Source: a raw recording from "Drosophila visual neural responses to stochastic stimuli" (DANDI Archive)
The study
The authors image neurons of the motion-detection circuit in the optic lobe of living fruit flies by two-photon microscopy while the flies view visual stimuli. They alter ion channel expression in single cell types to ask how the timing of inputs to the direction-selective T4 and T5 cells relates to the speed tuning of motion detection.

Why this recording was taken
It is one of many, from a female control fly with no manipulation listed (Mi1_GC6f); other flies in the collection carry, for example, RNAi against the sodium channel para in Mi1. Mi1 neurons, excitatory medulla inputs to T4, carry GCaMP6f, which brightens as calcium rises. There is one grayscale fluorescence panel, 195 frames over 0 to 59.69 s, an excerpt (raw frames 3983-4762 of 11576) with 4 raw frames averaged per frame, about 0.31 s apart if the stated 13 Hz is right (the series header says 3 Hz). Brief changes may be blurred. Contrast is fixed; frames seem already motion-corrected, so jumps or black margins can occur; bleaching is uncorrected. Stripes or uniform flicker are probably stray stimulus light. The stimulus in this clip, scale and orientation are not recorded. The clip was not chosen for its content and may be uneventful.

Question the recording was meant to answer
Does calcium in unmanipulated Mi1 neurons change over time during a visual stimulus session and, if so, where and how fast?

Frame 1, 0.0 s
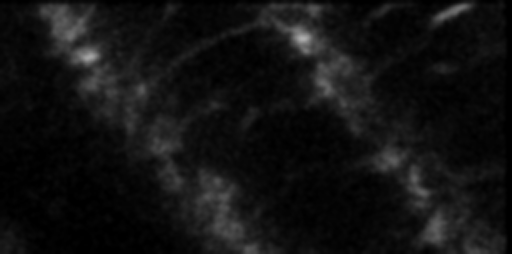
Mi1 neurons are columnar cells, roughly one per visual column, that carry brightness signals through the medulla. From other work, light increments hyperpolarise the photoreceptors' target L1, which reduces its inhibitory glutamate release, with GABAergic inhibition also helping to shape the ON response (PMC6845231). Mi1 then depolarises, calcium enters its terminals, and acetylcholine is released onto T4 dendrites in layer M10. T4 compares this input with differently timed inputs from neighbouring columns, so the speed of Mi1 affects which motion speeds T4 prefers. Voltage-gated channels such as para could shape that speed. This control fly shows Mi1 with its channels intact, and GCaMP6f will report whether and how fast calcium rises and falls.

The Mi1 arbors form two roughly parallel bands of patchy neuropil, joined by thin neurites. Neurites also continue beyond the second band but not visibly beyond the first. Mi1 branches in M1, M5 and M9/10, so the second layer is probably M5 and the first probably M9/10, where T4 is contacted. Most arbors glow modestly, while one compact spot near the same end of each band is much brighter. Those spots may hold more calcium, more indicator or denser membrane in focus; only changes over time will separate these.

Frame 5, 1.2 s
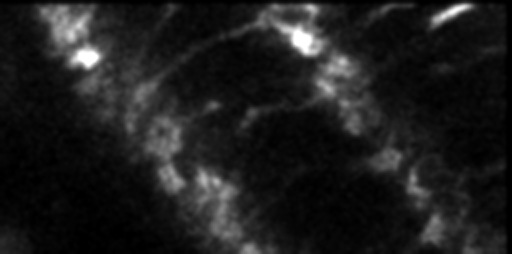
Mi1 neurons probably depolarised together: calcium rose in both arbor layers within the same 0.3 s step. The arbors stayed dim, sagging slightly to 0.6 s, then GCaMP6f brightened sharply by 0.9 s and further in most places by 1.2 s. The dark spaces changed very little, which argues against stray stimulus light. Patches kept their places, although some look crisper, so a small focus shift may contribute.

A brightness increment relieving L1's inhibition is the likely cause, but the stimulus is unknown. Neither layer visibly leads, and the neurites between them brighten too, roughly doubling, as expected if depolarisation spreads along each cell faster than this sampling resolves.

The rise is broad but uneven. The two compact spots become very bright and reach the display limit, and the patch beside the first spot and most arbors of both layers roughly double. Only the outermost arbors of the second layer change little. Those columns may be seeing different light, or differ in indicator level or focus. Calcium now clearly adds to the spots' brightness, though their resting difference remains unexplained.

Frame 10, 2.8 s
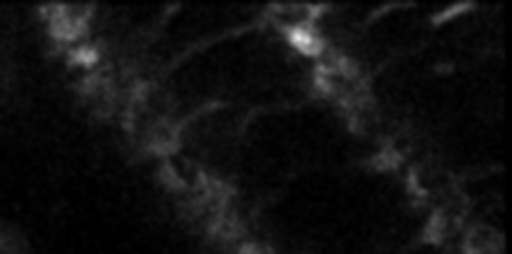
Mi1 calcium is falling back after the shared rise, as expected if the depolarisation ended and pumps and exchangers cleared the calcium. Both spots held at the display limit to 1.5 s, which hides their true peaks, then both layers dimmed together by 1.8 s and further by 2.2 s. The decline paused around 2.5 s, and the arbors were clearly dim by 2.8 s. The fall thus takes a little over a second, slower than the rise. GCaMP6f's own decay is probably only part of that, so calcium or a weakened drive may linger.

The two spots differ: the first is back at its starting level, while the second is still above its own and is the brightest arbor site. The patch beside the first spot rose and fell with the rest and has also returned to its starting level, so its column shares the response.

Some neurite stretches and a faint arbor look clearer than before while others dim, so a small focus shift may contribute, although the decline across both layers is probably calcium.

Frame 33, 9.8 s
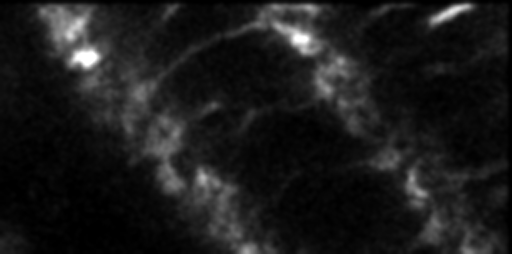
Mi1 neurons went through two smaller shared rises soon after the first, a quiet period, and then another strong rise. Calcium climbed in both layers to peaks at about 3.7 and 4.3 s, about 0.6 s apart, with the spots again touching the display limit and other arbors reaching around half their first gain. It then sank to a low level through 7.4 and 8.6 s. By 9.8 s both spots, most of the first spot's layer and the neurite slanting between the layers had brightened strongly, mostly within the final 0.3 s. Repeated drive to L1 and Mi1 by light increments would explain this, though the stimulus remains unknown.

The outermost arbors of the second layer kept their own schedule: they brightened around 6.2 to 6.5 s while other arbors dimmed, and again around 9.2 s, then were already falling at 9.8 s. A neurite leading away from them brightened too. Those columns may see light change at other times, though a local focus change remains possible.

The slanting neurite runs from near the second spot to arbors well past the first. The two spots therefore probably belong to different columns, which could explain their separate time courses.

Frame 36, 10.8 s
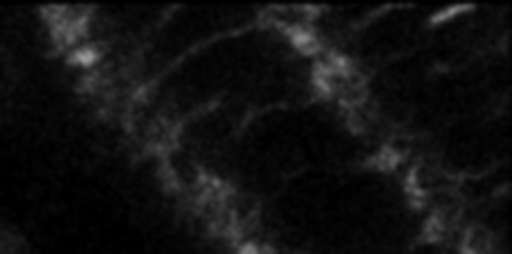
Mi1 calcium is falling again, so the latest shared rise was also brief: both arbor layers dim within about a second, much as they did after the first. The drive from L1 has probably weakened, letting pumps and exchangers clear calcium, and acetylcholine release onto T4 should fall with it. In other flies, Mi1 calcium jumps at light onset and decays to a plateau within 2 s (PMC6845231), so a fall this quick does not by itself show that the light had gone.

The decline is uneven. The second spot loses most of its excess by 10.2 s, while the first is still very bright then and drops mainly by 10.5 s, with little further loss by 10.8 s. The first started at the display limit, so its early fall may be hidden. The patch beside it dims in step with it.

The second layer's arbors just beyond its spot dim less, having gained less. Its outermost arbors lose about a third of their signal, continuing the fall they had begun before the others peaked. Some neurite stretches sharpen elsewhere, so a slight focus shift may contribute.

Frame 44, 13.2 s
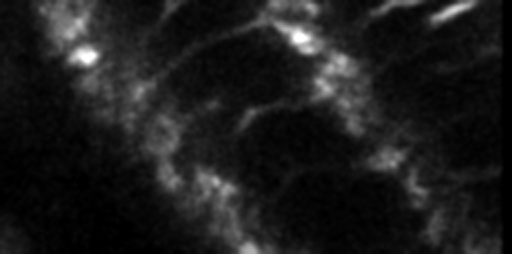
Mi1 neurons went through another shared calcium rise and then a renewed one before the calcium had cleared. Calcium reached a low point across both layers at 11.1 s, recovered strongly by 11.7 s and stayed raised until about 12.3 s. It slipped partway back by 12.6 s, recovered slightly at 12.9 s, then jumped within the final 0.3 s step, leaving both compact spots among the brightest sites. Renewed drive from L1 before pumps and exchangers finished clearing would explain this. Closely spaced rises like these also followed the first response, whereas several quiet seconds came in between; this would suit an irregular stimulus, although none is documented here.

The patch beside the first spot brightened with it, as in the earlier rises.

The outermost arbors of the second layer did the opposite, showing most at 12.6 s, when the rest dipped, and fading by 13.2 s. Those columns might prefer other moments, but the tissue also shifted slightly and neurites sharpened, so a focus change could contribute to this and inflate some of the brightening.

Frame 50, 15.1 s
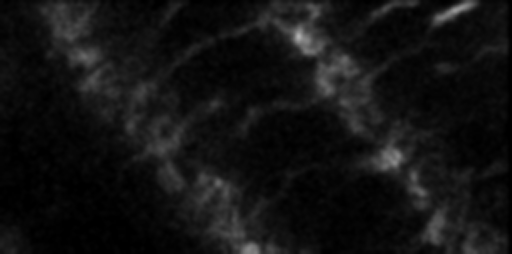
Mi1 calcium is clearing again after the renewed rise, and by 15.1 s both arbor layers are dim. Most cells probably lost their drive from L1, so extrusion outpaced entry and acetylcholine release onto T4 should have fallen. The decline was not smooth. Calcium fell until 14.2 s, then both spots and most arbors brightened at 14.5 s before dimming again over two steps. In the second layer and in the first layer's far arbors this bump matched or exceeded the level at 13.2 s, while the first spot and its patch gained less. A brief renewed depolarisation, stronger in some columns than others, is therefore likely, although it occupies one time point and movement could exaggerate it.

The first spot lost almost all its excess and now approaches neighbouring arbors. This suggests that much of its earlier brightness was calcium, not extra indicator, although focus may contribute. The second spot kept more signal.

Toward the far end of the second layer, one compact arbor joined the bump and ended near its 13.2 s level, and the outermost arbors changed little. Their columns may see different light changes, but several neurites also became more continuous, so a focus shift is an alternative.

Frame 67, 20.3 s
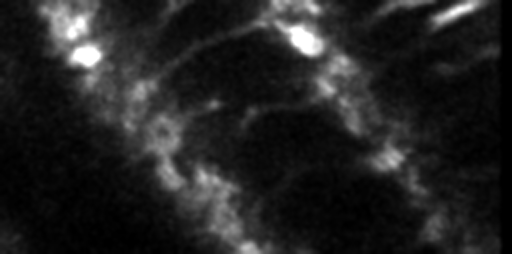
Mi1 neurons held calcium low for over four seconds, then depolarised together again, probably when L1's inhibition lifted in many columns at once. Both arbor layers stayed dim through 19.4 s, and by 20.3 s nearly all the first layer and much of the second had brightened, a rise of at most 0.9 s. The dark spaces between arbors barely changed, so calcium explains this better than stray light. Another long gap after closely spaced rises fits irregular drive better than a steady rhythm.

Both spots and part of the patch beside the first reach the display limit, hiding their true peaks; arbors along the first layer more than double. At 16.6 to 16.9 s the first spot had a small bump of its own, so its column may have kept or gained a little more calcium.

In the second layer a compact arbor toward the far end began brightening by 19.1 s, ahead of the rest, and doubled, while the outermost arbors gained only about a quarter to a half. Those columns may receive different input, but focus could contribute.

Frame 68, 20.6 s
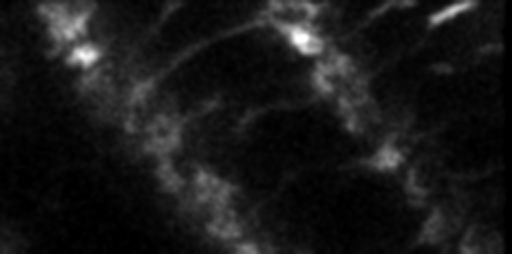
Mi1 calcium is already falling one 0.3 s step after the shared rise, so the depolarisation was probably brief: L1's inhibition likely returned, calcium entry dropped and extrusion took over. Both arbor layers dim together and lose roughly half of what they had gained, including the patch beside the first spot and the arbors around and beyond the slanting neurite's junction. Both spots fall below their saturated level but remain the brightest arbor sites; because saturation hid their peaks, their true loss cannot be compared with their neighbours'. GCaMP6f decays over a few tenths of a second in other neurons, so a drop this quick could follow a prompt end to calcium entry.

The second layer's arbors near its spot lose a similar share, the compact arbor less, and the outermost arbors, which gained least, have least to lose. The slanting neurite and the bright neurite beyond the second layer dim as well, as expected if calcium falls along whole cells. A faint ring-shaped arbor stays visible near the far end, so focus may contribute a little, but the widespread dimming favours falling calcium.

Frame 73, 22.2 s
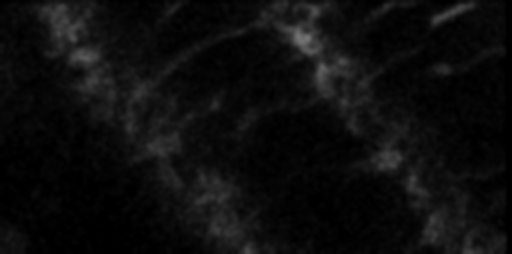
Mi1 neurons finish clearing the calcium from the shared rise, leaving both arbor layers dim by 22.2 s. Most of the first spot's remaining excess goes by 20.9 s. The decline then stalls, with a small rebound around 21.2 s that is too close to frame-to-frame flicker to call a new response, before both layers sink again. Including the first drop, the fall lasts nearly two seconds, too long for GCaMP6f's decay alone if drive had stopped abruptly. A prompt end to drive therefore fits only the early part; lingering calcium or a weakening input from L1 probably sustains the tail.

The first spot now barely exceeds its neighbours, while the second stays bright until 21.5 s and then falls. Its column may be driven longer or clear calcium more slowly.

The compact arbor toward the second layer's far end falls with the rest, to about half its level at the start of this interval. The outermost arbors end slightly lower, having gained little in the first place.

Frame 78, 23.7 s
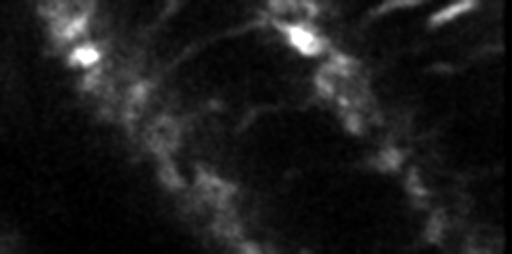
Mi1 neurons depolarised together again, probably as L1's inhibition lifted, and calcium climbed in both arbor layers within about 0.6 s. A small gain, mainly in the two spots, came at 22.5 s but did not build, so a separate weak response is uncertain. From 23.1 s calcium rose steeply over two steps. This rise starts about 3 s after the last, adding to the irregular spacing.

The second spot nears the display limit by 23.4 s, whereas the first gains most by 23.7 s. Its column may be driven slightly earlier, but it also started brighter and saturation hides its later course. The patch beside the first spot responds too.

The slanting neurite brightens less than at 9.8 s, while a neurite beyond the second layer brightens by 23.1 s, before the arbors. Focus may have shifted, but the broad arbor rise favours calcium. The second layer's outermost arbors join from a low level, gaining half or more by 23.4 to 23.7 s.

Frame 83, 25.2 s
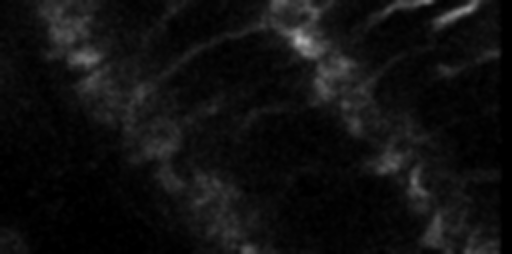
Mi1 neurons held calcium high for roughly 0.6 s, then cleared it quickly, as expected if L1's inhibition stayed lifted before returning. Both layers dipped slightly at 24.0 s and recovered by 24.3 s, a wobble too small to call a new response. Calcium then fell through 24.6 s and most steeply by 24.9 s, leaving most arbors dim at 25.2 s. The response around 20.3 s began falling within one step but had a longer tail, so these time courses probably depend on how long the input lasts as well as on extrusion and GCaMP6f decay. The fast fall here supports residual drive behind that earlier tail.

Both spots lose most of their excess together, which weakens the idea that the second spot's column clears calcium more slowly, although saturation hid their early course. The patch beside the first spot dims too.

The second layer's far-end arbors again hold their signal while neurites sharpen nearby, so a focus shift may mask a decline there.

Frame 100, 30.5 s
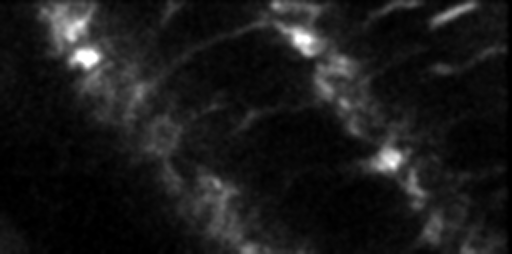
Mi1 neurons kept calcium low for about four seconds, then depolarised together again, probably as L1's inhibition lifted. Most arbors brightened only slightly at 26.2 s, but the second layer's outermost arbors nearly doubled then and soon faded. A neurite beyond the second layer and the small arbor it leads to stayed raised from about 26 to 29 s while other arbors were dim. Single columns may therefore have been active alone, though the tissue also drifted slightly.

Calcium then rose strongly in both layers from 29.8 to 30.5 s, roughly 6 to 7 s after the previous rise began, adding to the irregular spacing. The first spot reaches the display limit and the patch beside it responds strongly, while arbors further along that layer gain less. Drive or indicator level therefore probably differs between columns.

A compact arbor toward the second layer's far end now brightens almost as much as that layer's spot, more than in any earlier response, and the thin neurite leading from it toward the first layer brightens too. The outermost arbors gain little. The slanting neurite and the bright neurite beyond the second layer also brighten, as expected if depolarisation spreads along the cells.

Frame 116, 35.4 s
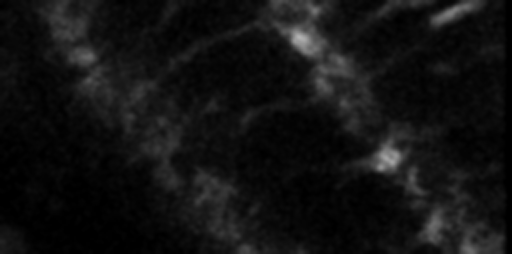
Mi1 neurons kept calcium partly raised for about four seconds before clearing it, unlike the earlier responses, which mostly fell within one to two seconds. The plateau was built from repeated rises: after sagging by 32.6 to 32.9 s, both layers brightened again at 33.2 to 33.5 s, with both spots back at the display limit, and once more at 34.5 s. They then fell sharply by 35.4 s, within 0.9 s. Because extrusion can work that quickly, repeated relief from L1's inhibition probably sustained the plateau, and acetylcholine release onto T4 would probably have been prolonged too. In other flies, Mi1 calcium can also hold a plateau during a long light step (PMC6845231).

The compact arbor toward the second layer's far end differs: it peaks at the display limit near 31 s, declines slowly and is still bright at 35.4 s. Its neurites on both sides and a small arbor at the first layer's far end rise with it, so this may be a single Mi1 column with its own prolonged calcium signal, although a local focus change could also bring one cell into view.

The second layer's outermost arbors fade from 31.1 to 32.0 s and partly return by 35.4 s.

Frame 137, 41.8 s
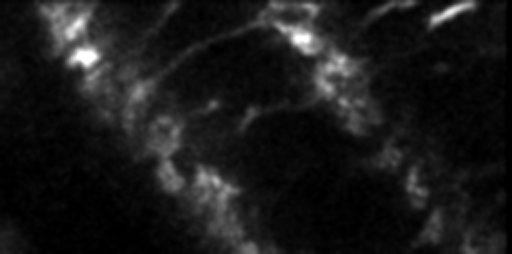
Mi1 neurons kept calcium low for about five seconds, then depolarised together strongly, probably as L1's inhibition lifted across many columns. The first spot made small gains at 37.8 and 39.4 s, and at 40.0 s both spots and the patch rose modestly before fading by 40.6 s; a weak response around 40.0 s is plausible. Calcium then climbed over 1.2 s, slowly at first and fastest in the last 0.3 s, so by 41.8 s both spots and the patch beside the first are very bright. Arbors well along the first layer also gain clearly, more than at 30.5 s, so their weak gain then was not a fixed property. The slanting neurite brightens too, as expected if depolarisation spreads along each cell, while the background stays dark.

The compact arbor toward the second layer's far end did the reverse: it lost most of its brightness by 37.5 s and hardly joined this rise. The small first-layer arbor that had brightened with it faded as well, so its column may have cleared calcium slowly and then received different light, or the cell may have left focus.

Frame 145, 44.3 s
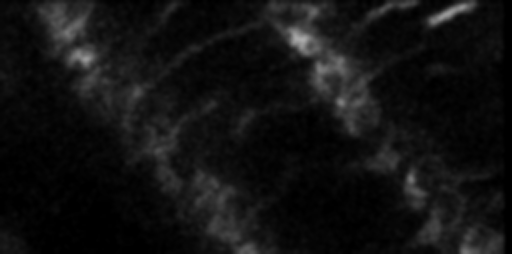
Mi1 neurons cleared calcium only after two further rises, probably because relief from L1's inhibition weakened and was twice renewed before ending. Both layers dimmed sharply by 42.2 to 42.5 s, but arbors blurred and the bright neurite beyond the second layer faded too, so movement or focus may exaggerate that drop. By 42.8 s both spots had rebounded. After a decline to 43.4 s, calcium rose again in both layers at 43.7 s, with both spots at the display limit; it was still raised at 44.0 s and fell steeply in the last 0.3 s step. This second rise was clearly a shared response: second-layer arbors near their spot and the neurite beyond them were brighter than at 41.8 s.

The layers recovered differently. The second layer regained or passed its 41.8 s level, while first-layer arbors around the slanting neurite's junction regained only part of theirs. Different columns may have received different drive, but a tilted focus shift could also do this. The second layer's outermost arbors rose through 43.4 to 44.0 s and then dimmed with the rest at 44.3 s.

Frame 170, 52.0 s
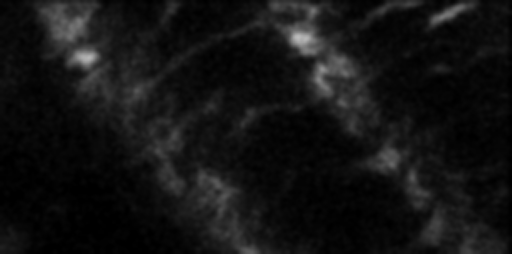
Mi1 neurons kept calcium fairly low for several seconds, then held a modest rise for about two seconds that is fading at 52.0 s. A small shared rise came first, at 44.9 to 45.2 s, mainly in the two spots. The first spot was weakest at 46.8 s, with only small gains until 49.5 s, so L1's inhibition probably kept most cells near rest and acetylcholine release onto T4 low. By 49.8 s both spots, the patch beside the first and arbors along the first layer, including those past the slanting neurite's junction, had brightened within 0.3 s. They stayed raised until about 51.7 s, when the second spot was near its highest, and then dipped. The response is much weaker than those at 20.3 or 41.8 s, but it involves both layers; weaker drive to many columns could explain it.

The second layer's outermost arbors again depart from the rest: they are dim at 45.5 s, brightest around 46.5 to 46.8 s while the spots are low, raised again at 49.5 s, and dim by 52.0 s. Nearby neurites brighten with them, so separately timed calcium in those columns is possible, with focus an alternative.

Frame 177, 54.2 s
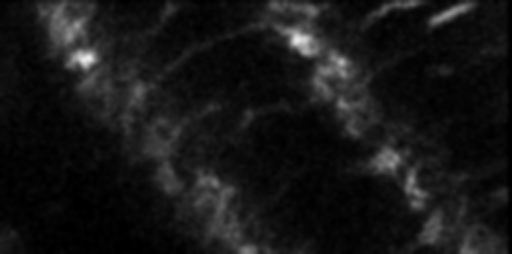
Mi1 neurons lost the modest calcium rise, then depolarised again more strongly, probably as L1's inhibition returned and lifted once more. Both spots and most arbors dimmed further within 0.3 s and stayed low through 52.9 s, so the modest response had ended before this one began. By 53.5 s calcium had risen in both layers, within 0.6 s. It fell partway by 53.8 s, and both spots brighten slightly again at 54.2 s, so some drive or uncleared calcium probably persists.

The second layer gains most this time: its spot reaches the display limit, the arbors just beyond it and the compact arbor toward its far end roughly double in step, and the outermost arbors more than double. The far arbors therefore can follow the shared rhythm, so their usual departures are not a fixed property. First-layer arbors past the slanting neurite's junction gain less, suggesting weaker drive there. The neurite beyond the second layer brightens and dims with the arbors; calcium spreading along cells could explain this, but so could focus.

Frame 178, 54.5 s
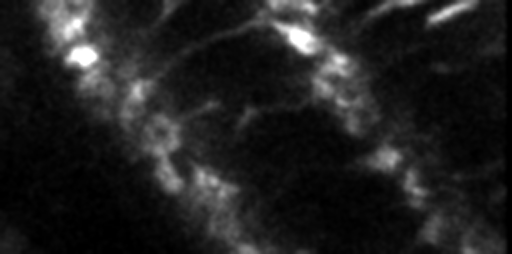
Mi1 neurons took up calcium again before the last rise had cleared, probably because L1's inhibition lifted a second time about a second after the response seen at 53.5 s. Within one 0.3 s step both spots reach the display limit, the patch beside the first brightens strongly, and first-layer arbors at and past the slanting neurite's junction roughly double. Those arbors gained less at 53.5 s, so their drive can vary between closely spaced responses and is not simply weak.

The second layer gains mainly at its spot and the adjoining arbors. The compact arbor toward its far end gains only modestly, and the outermost arbors hardly change. This reverses the balance of the previous rise, so columns may have received light changes at different moments. The neurites between the layers and beyond the second brighten as well, which supports calcium rising along whole cells, although a tilted focus change could still exaggerate the difference between layers.

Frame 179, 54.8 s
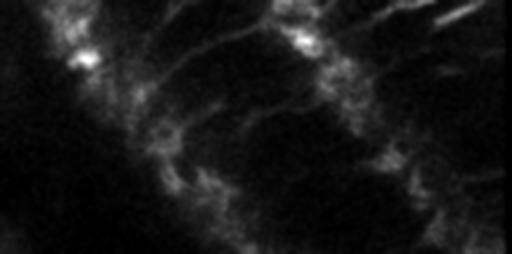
Mi1 calcium is already falling one 0.3 s step after the renewed rise, so this second depolarisation was probably brief: L1's inhibition likely returned, entry dropped and extrusion took over. The patch beside the first spot and the first-layer arbors at and past the slanting neurite's junction lose much of their recent gain. Both spots shrink and dim but remain the brightest arbor sites; they were at the display limit, so their true loss is hidden. The quick turnaround resembles 20.6 s and fits drive that ends soon after it begins.

The second layer's spot and adjoining arbors dim, and its compact arbor and outermost arbors lose about a third or more of their signal, so here the far columns do join the shared decline.

The neurites between the layers and the bright one beyond the second layer dim too, as expected if calcium falls along whole cells. The tissue shifted and some arbors changed texture, so focus may contribute, but the broad loss still favours falling calcium.

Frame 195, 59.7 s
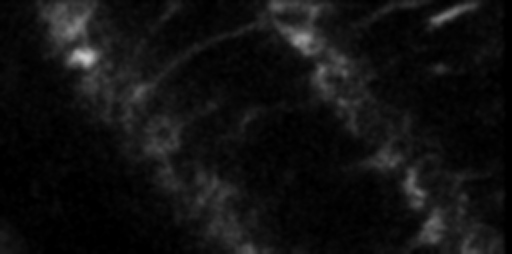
Mi1 neurons cleared the calcium left from the paired rises, then probably began a weak, local response. A small rebound, mainly in the spots, came at 55.7 s. By 56.3 s the first spot had lost most of its excess and both layers had dimmed, about 1.5 s after the quick initial drop, so extrusion or a fading input again leaves a tail. Calcium stayed low through 58.5 s. By 58.8 s the first spot and the patch beside it brightened, with a smaller gain in the second spot, and the first spot was still raised at 59.7 s. First-layer arbors past the slanting neurite's junction stayed dim, so L1's inhibition may have lifted in only some columns, unlike the broader modest response near 50 s.

The second layer's outermost arbors brightened around 56.3 to 57.2 s while the other arbors stayed low; nearby neurites brightened too, so this may be those columns' own calcium or a local focus change.

Over the minute, calcium in these Mi1 neurons clearly changed: shared rises took about 0.3 to 1 s, and falls from a fraction of a second to about two. Without the stimulus record, their lag behind light remains unknown.

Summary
Mi1 neurons carry brightness signals through the medulla column by column. From other work, light increments reduce L1's glutamate release, with GABAergic inhibition also shaping the ON response (PMC6845231), so Mi1 depolarises, calcium enters and acetylcholine reaches T4. Here GCaMP6f reported repeated calcium rises shared by two Mi1 arbor layers, probably M9/10 (first) and M5 (second), because neurites continue beyond only the second. Clear rises peaked near 1.5, 9.8, 12.3, 13.2, 14.5, 20.3, 23.7–24.3, 30.5–31, 33.2–33.5, 34.5, 41.8, 43.7, 53.5 and 54.5 s, with smaller ones at 3.7, 4.3 and 44.9 s, and quiet stretches of several seconds between clusters. Most calcium cleared within one to two seconds, but repeated rises kept it partly raised from 30.5 s until a sharp fall by 35.4 s. A modest rise in both layers lasted from 49.8 to 51.7 s, and a weak local one began at 58.8 s. The irregular spacing fits irregular light drive, though no stimulus is documented. At 59.7 s most arbors were near their dim starting level, and resting brightness did not fall over the minute. Relief from inhibition, channel activity and transmitter release are inferred, not seen.

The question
The movie answers it partly. Calcium very probably changes over time: many arbors in both layers brighten and dim together, with no lag between layers at this sampling, while the background stays dark. Changes are strongest in the two compact spots and the patch beside the first, but arbors along both layers often double. The second layer's outermost arbors mostly follow their own time course, joining the rest at 53.5 s; local focus changes could contribute. Rises took about 0.3 to 1 s; falls could take half of the gain in 0.3 s and usually ended within one to two seconds. Averaging, GCaMP6f kinetics, saturation and the uncertain frame rate limit these figures. Without stimulus times, a visual cause and response lag cannot be shown.

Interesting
1. Columns may be driven separately. The second layer gained most at 53.5 s, the first at 54.5 s. From 30.5 s a compact arbor, its neurites on both sides and a small first-layer arbor stayed raised together, as if one Mi1 cell had its own prolonged signal. Confidence is moderate, because a local focus change could bring one cell into view. Receptive-field mapping with volumetric imaging would test it.

2. Calcium decay varies: falling within one 0.3 s step at 20.6 s, but lasting seconds after 30.5 s, where renewed rises at 33.2–33.5 and 34.5 s were visible. Input pattern may set the decay more than extrusion does. Confidence is moderate. Flashes of known duration with voltage and calcium imaging would separate these.

3. The compact spots brighten most, yet the first sometimes falls to nearly its neighbours' level (15.1, 22.2 s). They may be arbor sites with especially large calcium entry. Confidence is low, because indicator density and focus also matter. A co-expressed red reference and single-cell labelling would show whether the calcium change itself is larger.

